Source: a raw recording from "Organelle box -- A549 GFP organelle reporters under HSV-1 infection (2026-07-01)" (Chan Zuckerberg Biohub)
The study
Live A549 human lung adenocarcinoma cells, each well carrying one GFP-tagged organelle marker, were left uninfected or given mCherry-tagged herpes simplex virus 1 (HSV-1) at MOI 3 and imaged on a spinning-disk confocal.

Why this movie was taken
It is one of 16 fields of the infected well with this marker; 9 uninfected fields come from well A4. The collection records organelle markers with and without virus; this field was not chosen for what it shows. Top left: GFP-tagged ACTB (actin cytoskeleton), a maximum projection that may not span the cells' whole depth. Top right: label-free phase reconstructed from brightfield, one plane. Bottom left: the virus's mCherry, which fills infected cells, one plane. Bottom right: Hoechst (DNA), one plane. Seven frames, at 0, 3, 6, 9, 12, 15 and 18 h after virus was added; 0.351 µm per pixel. Fluorescence is reduced in size and shown at gamma 0.7 with fixed contrast; the brightest parts can saturate. There is no correction for bleaching, drift or focus. Cells can move, divide or detach unseen between frames, and fields of one well may overlap and are not independent replicates.

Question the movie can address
What, if anything, changes over 18 h in the actin reporter, cell shape, viral mCherry and DNA stain, and when?

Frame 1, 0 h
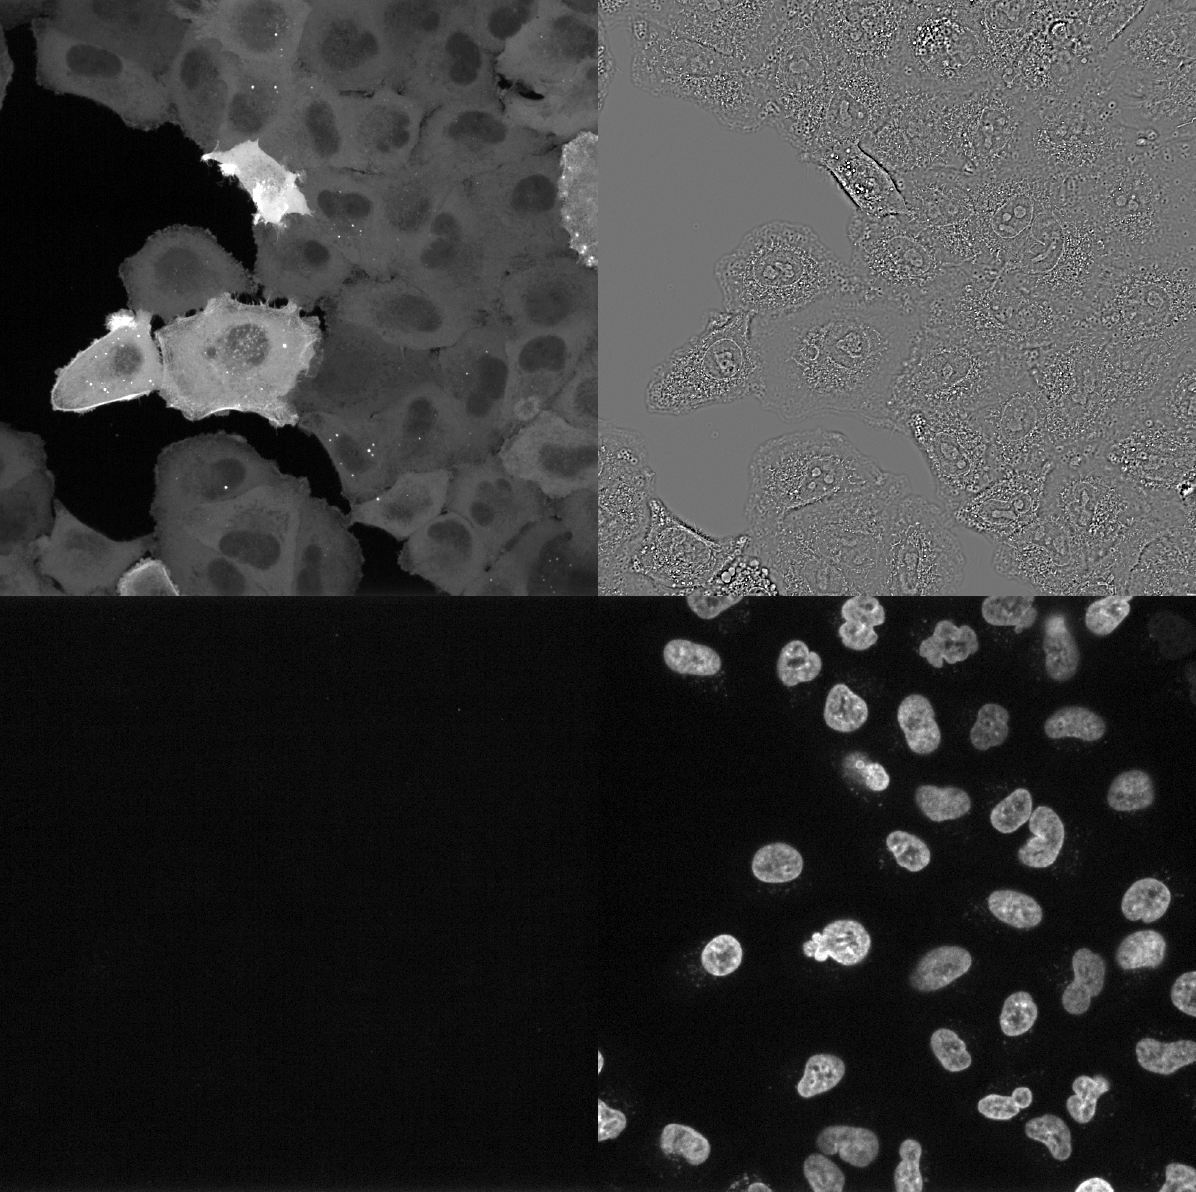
These A549 cells form a spread epithelial sheet beside open substrate, held in shape by an actin cortex, cell contacts and adhesions to the surface. Actin cycles between soluble monomers and filaments, and the ACTB-GFP reporter shows both: a diffuse cytoplasmic pool that leaves most nuclei darker, plus enrichment in ruffles and small spiky protrusions, clearest along free margins. Reporter level varies greatly, with a few cells far brighter than their neighbours; this probably reflects expression more than filament content, so each cell is best compared with itself over time.

In other work, HSV-1 fuses with the cell, its capsid travels along microtubules to the nuclear pores, and viral genes then switch on in sequence, with DNA replication displacing host chromatin and cells often rounding. At a nominal MOI of 3, random delivery would reach about 95% of cells. The mCherry reports viral gene expression rather than entry, and no cell shows it yet, so any incoming virus remains invisible.

The cells are flat and attached, with nucleoli visible in phase. Their nuclei look interphase, with textured Hoechst staining. Many are already lobed, and one brightly expressing cell has a cluster of nuclear blebs, so irregular nuclei alone cannot later be credited to infection.

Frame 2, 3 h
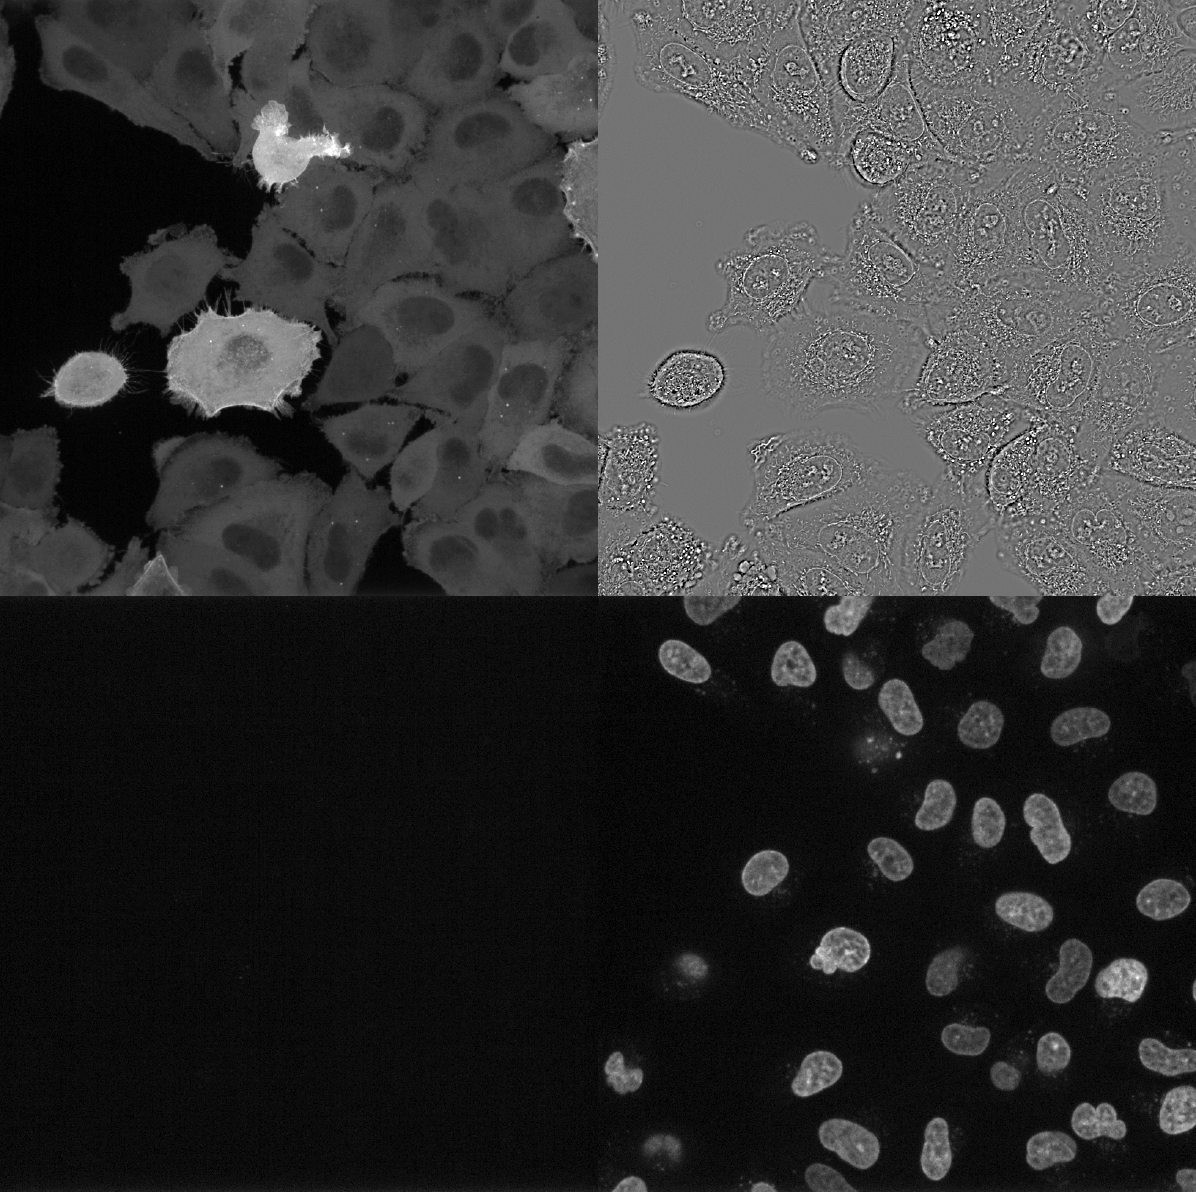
The sheet is starting to contract before any detectable viral gene expression, since the mCherry channel is still blank. Cell cover slips from about 80% to 77% of the field, while three uninfected fields each gain 6 to 7 percentage points. The bright marginal cell has pulled away from its bright neighbour and contracted to a compact oval, leaving thin ACTB-positive retraction fibres, some reaching toward that neighbour. The brightest cell of all has bunched up, with shaggy, ruffled projections, and several attached cells have drawn back into spiky, angular edges. In other work, partial loss of adhesion triggers cortical actomyosin remodelling that rounds cells and leaves retraction fibres (PMC10165398). Entry signalling, incoming viral proteins or early viral genes could be the cause; ordinary migration is unlikely because uninfected sheets advance, though handling around inoculation remains possible. Most cells are still spread.

The contracted cells' nuclei look dim and blurred, probably lifted out of the Hoechst plane, and the brightest cell's holds a few bright specks; neither shows clear mitotic chromosomes. Many other nuclei look smoother and more oval. Hoechst falls by about 40%, against 15 to 25% in uninfected cells, so bleaching or dye loss explains only part; focus, nuclear tension or early chromatin change could add to it.

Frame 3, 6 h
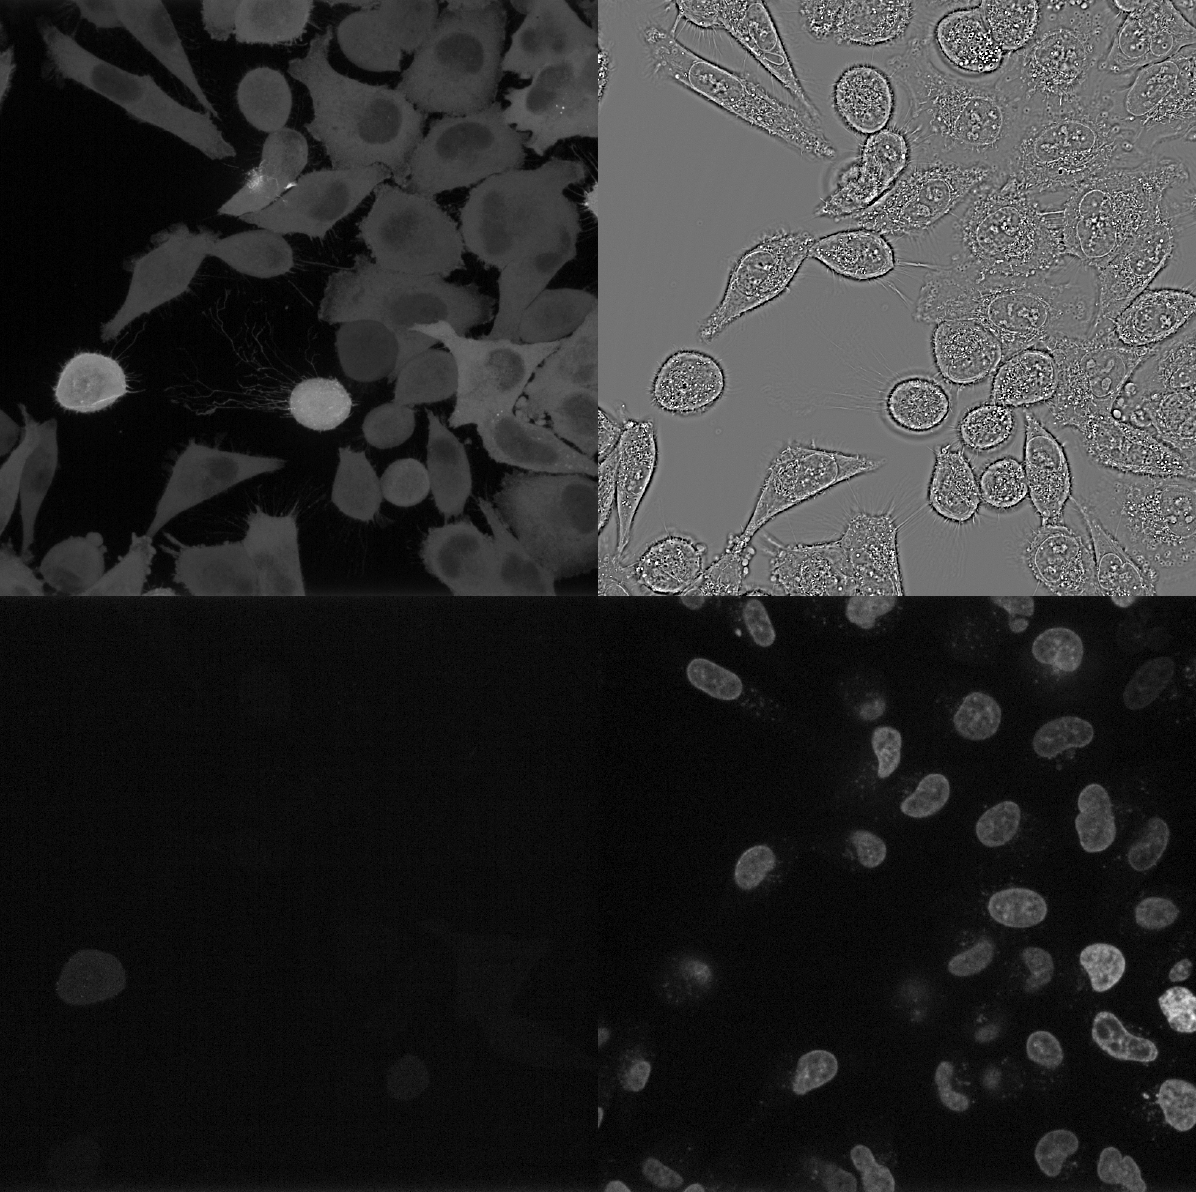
The sheet is coming apart as contraction spreads inward, just as the first viral gene expression becomes detectable. Cell cover drops from 77% to 58%, while uninfected sheets reach 83 to 90%, which favours a viral cause over migration, although inoculation stress is not excluded. Many cells have rounded up or narrowed into spindles; others, mainly deeper in the sheet, remain spread. The large ACTB-bright cell has drawn its body toward one end of its old footprint, leaving long, branching retraction fibres that probably mark surviving adhesion sites. The brightest cell of the field is reduced to small ACTB-bright patches, so it has probably died or mostly detached.

The mCherry is clear in the marginal cell that had rounded by 3 h, and fainter in a few others: small round cells and two adjoining spread cells. Those two differed in ACTB-GFP at 3 h, yet now show no visible boundary and equal mCherry. Fusion by viral glycoproteins on the cell surface (PMC8472851) could explain this, though overlap is possible. One of their nuclei already has Hoechst-poor holes, the earliest sign here of replication compartments displacing chromatin; most other attached nuclei remain interphase-like. The newly rounded ACTB-bright cell lacks mCherry, so bleed-through is unlikely, and rounding outpaces the reporter.

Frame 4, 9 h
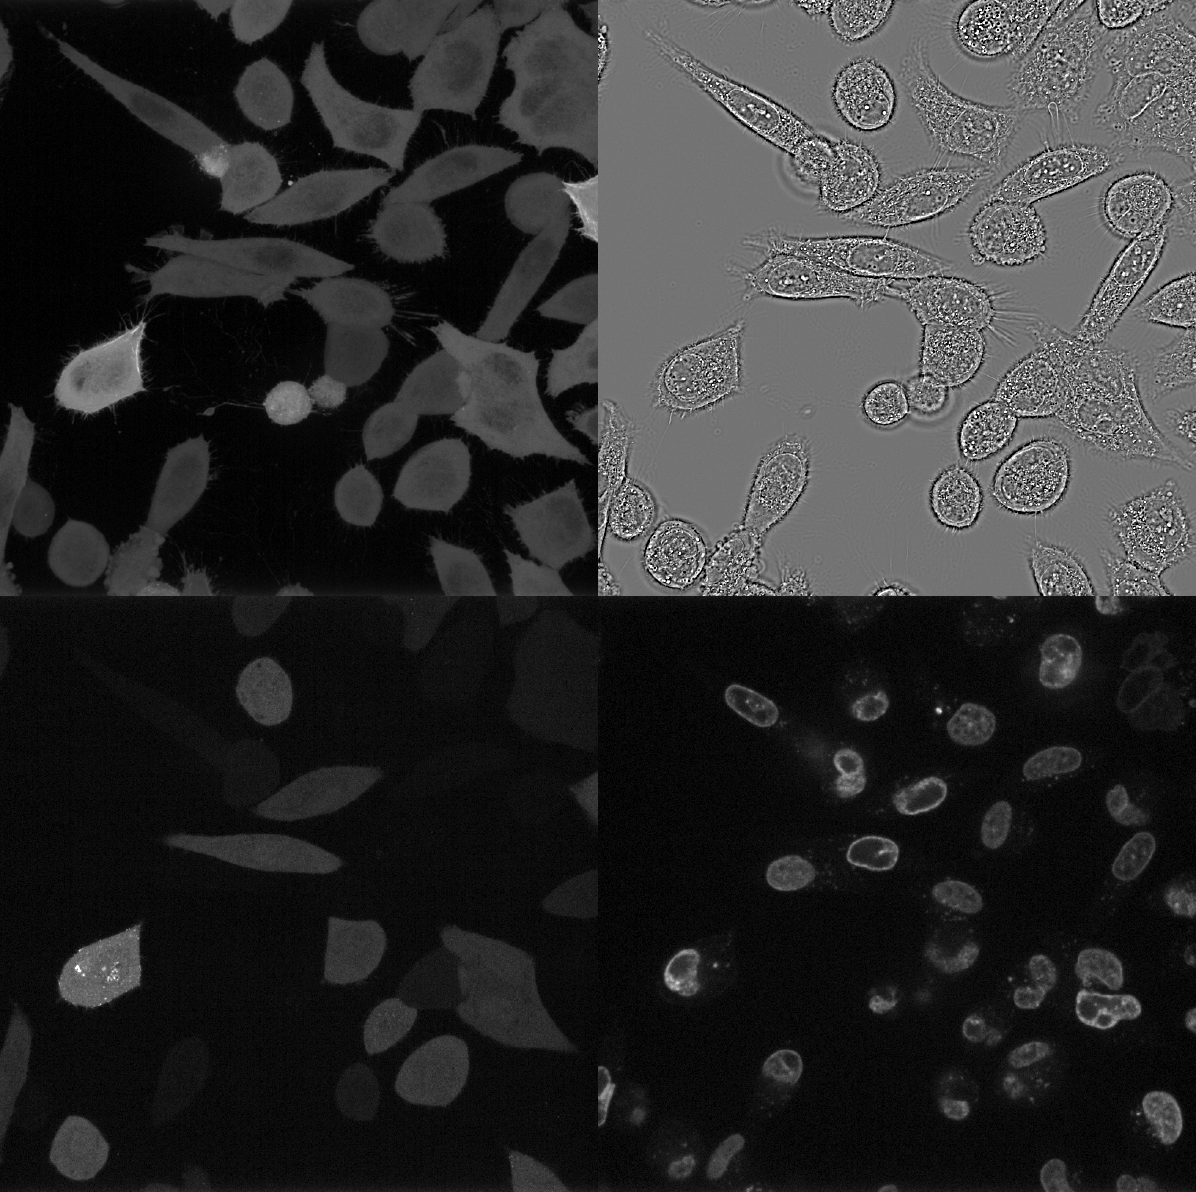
Viral gene expression has now switched on in many cells, with detectable mCherry spreading from about 4% to 54% of cell area, and the most strongly expressing nuclei are being reorganised. The mCherry is strongest in the marginal cell that lit first, which also has bright puncta near its nucleus of unknown identity. In that cell, two spindle cells and a spread polygonal cell, mCherry accompanies Hoechst-poor nuclear interiors with bright rims; about 40% of measurable nuclei look hollow, against 7 to 16% in uninfected fields. Several weak or negative cells keep a more even texture. This fits viral replication compartments pushing host chromatin outward (PMC6832731), though viral DNA itself is not labelled.

Some neighbours have probably fused. The polygonal cell holds two nuclei that have moved together in one evenly labelled cytoplasm, and bodies that were separate at 6 h now form one spread cell with at least three nuclei. Other touching cells keep sharply different mCherry levels, so contact alone does not mix them.

Cell cover falls to 43%, its lowest, as inner cells with little mCherry also narrow or round. Rounding is not one-way: the first marginal cell has respread, with ACTB along a tense edge. The other bright rounded cell is now two smaller, unequal but smooth and intact bodies without detectable mCherry; unequal division or fragmentation could explain them. Most of its retraction fibres are gone.

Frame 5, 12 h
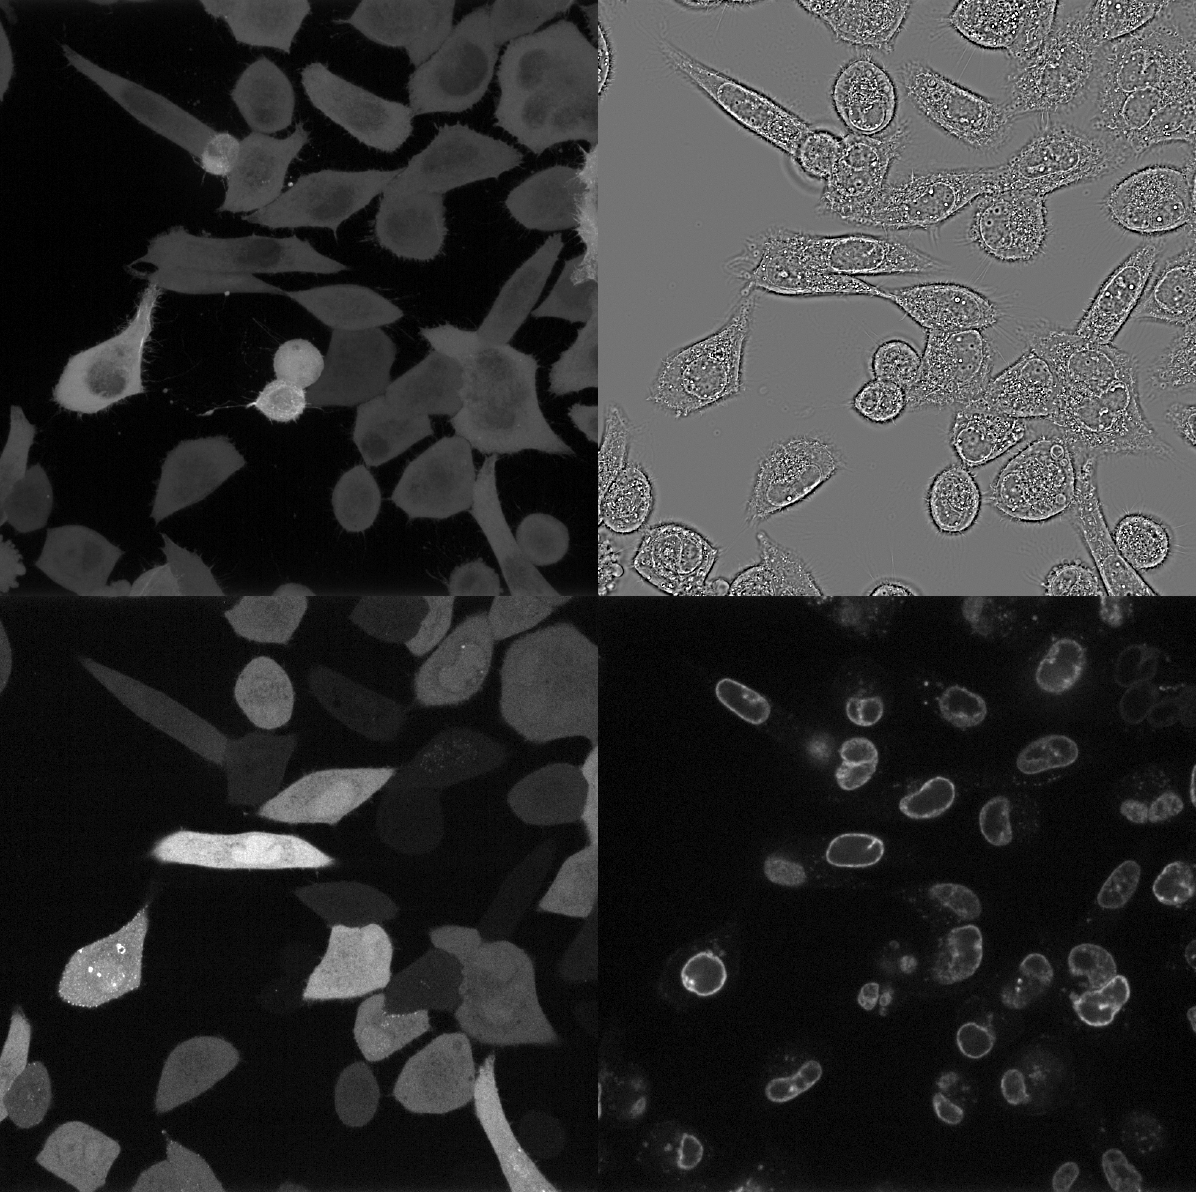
Viral gene expression is accelerating across the group: mCherry rises sharply in most positive cells and is now detectable over about 92% of cell area. A spindle cell, up roughly sevenfold, outshines the marginal cell that lit first, whose diffuse signal rises only about 1.6-fold while its puncta form larger spots and a ring, possibly vesicles or aggregates. In several cells the nucleus is brighter than the cytoplasm, perhaps because mCherry enters a nucleus with few organelles to exclude it. One weak expressor already shows fine mCherry granules within its nucleus.

This is when nuclear reorganisation becomes general: 22 of 25 measurable nuclei have hollow Hoechst interiors with thin rims, against about a tenth in uninfected cells. They include weak expressors and the marginal cell's rounder nucleus, consistent with expanding replication compartments.

Meanwhile, several contracted cells have respread and rejoined neighbours, including strongly mCherry-positive ones, so early rounding was partly reversible and does not track viral output. Recovery is small, however: cover rises only from 43% to 47%, while uninfected sheets are at 93 to 99%, so a brief handling shock alone is a poor explanation. ACTB-GFP remains cortical and cytoplasmic, without obvious collapse.

The two ACTB-bright bodies are now similar in size and intact, each with small DNA masses, so aberrant division fits better than apoptosis, which remains possible.

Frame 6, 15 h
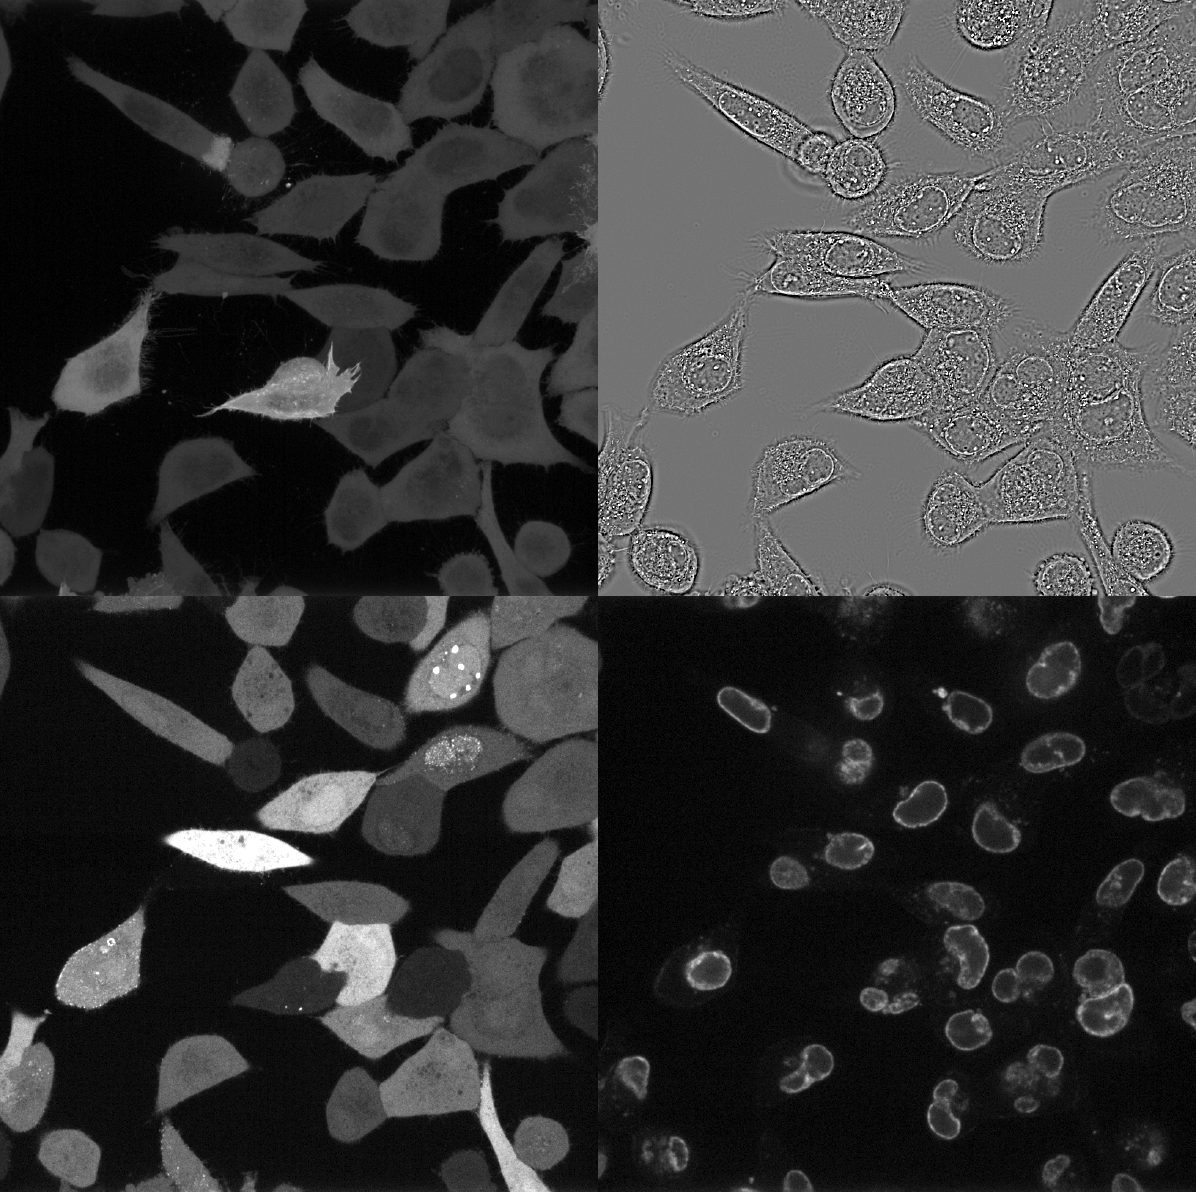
Late viral output now takes different forms in different cells while the actin system still supports spreading. Diffuse mCherry rises in most weakly positive cells, but two cells concentrate it in the nucleus: one packs the fine granules first seen at 12 h into brighter, lobed domains, while another grows several large, bright foci from a few specks. These could be viral assembly or replication sites, or mCherry aggregates; the label's fusion partner is unknown. Hollow, rimmed Hoechst patterns persist in nearly all measurable nuclei (18 of 20), whereas a barely positive spindle cell keeps an evenly stained nucleus, which ties the pattern to advancing infection.

The two ACTB-bright bodies have given way to what looks like one spread cell with a ruffled, spiky edge, several small DNA masses and weak, even mCherry. Apoptosis is therefore unlikely. Aberrant mitosis followed by failed cytokinesis would fit, but so would renewed fusion of the two bodies, since other neighbours here seem to have fused; overlap also remains possible. Elsewhere, a small attached cell has rounded up with only weak mCherry, so rounding still does not track reporter level.

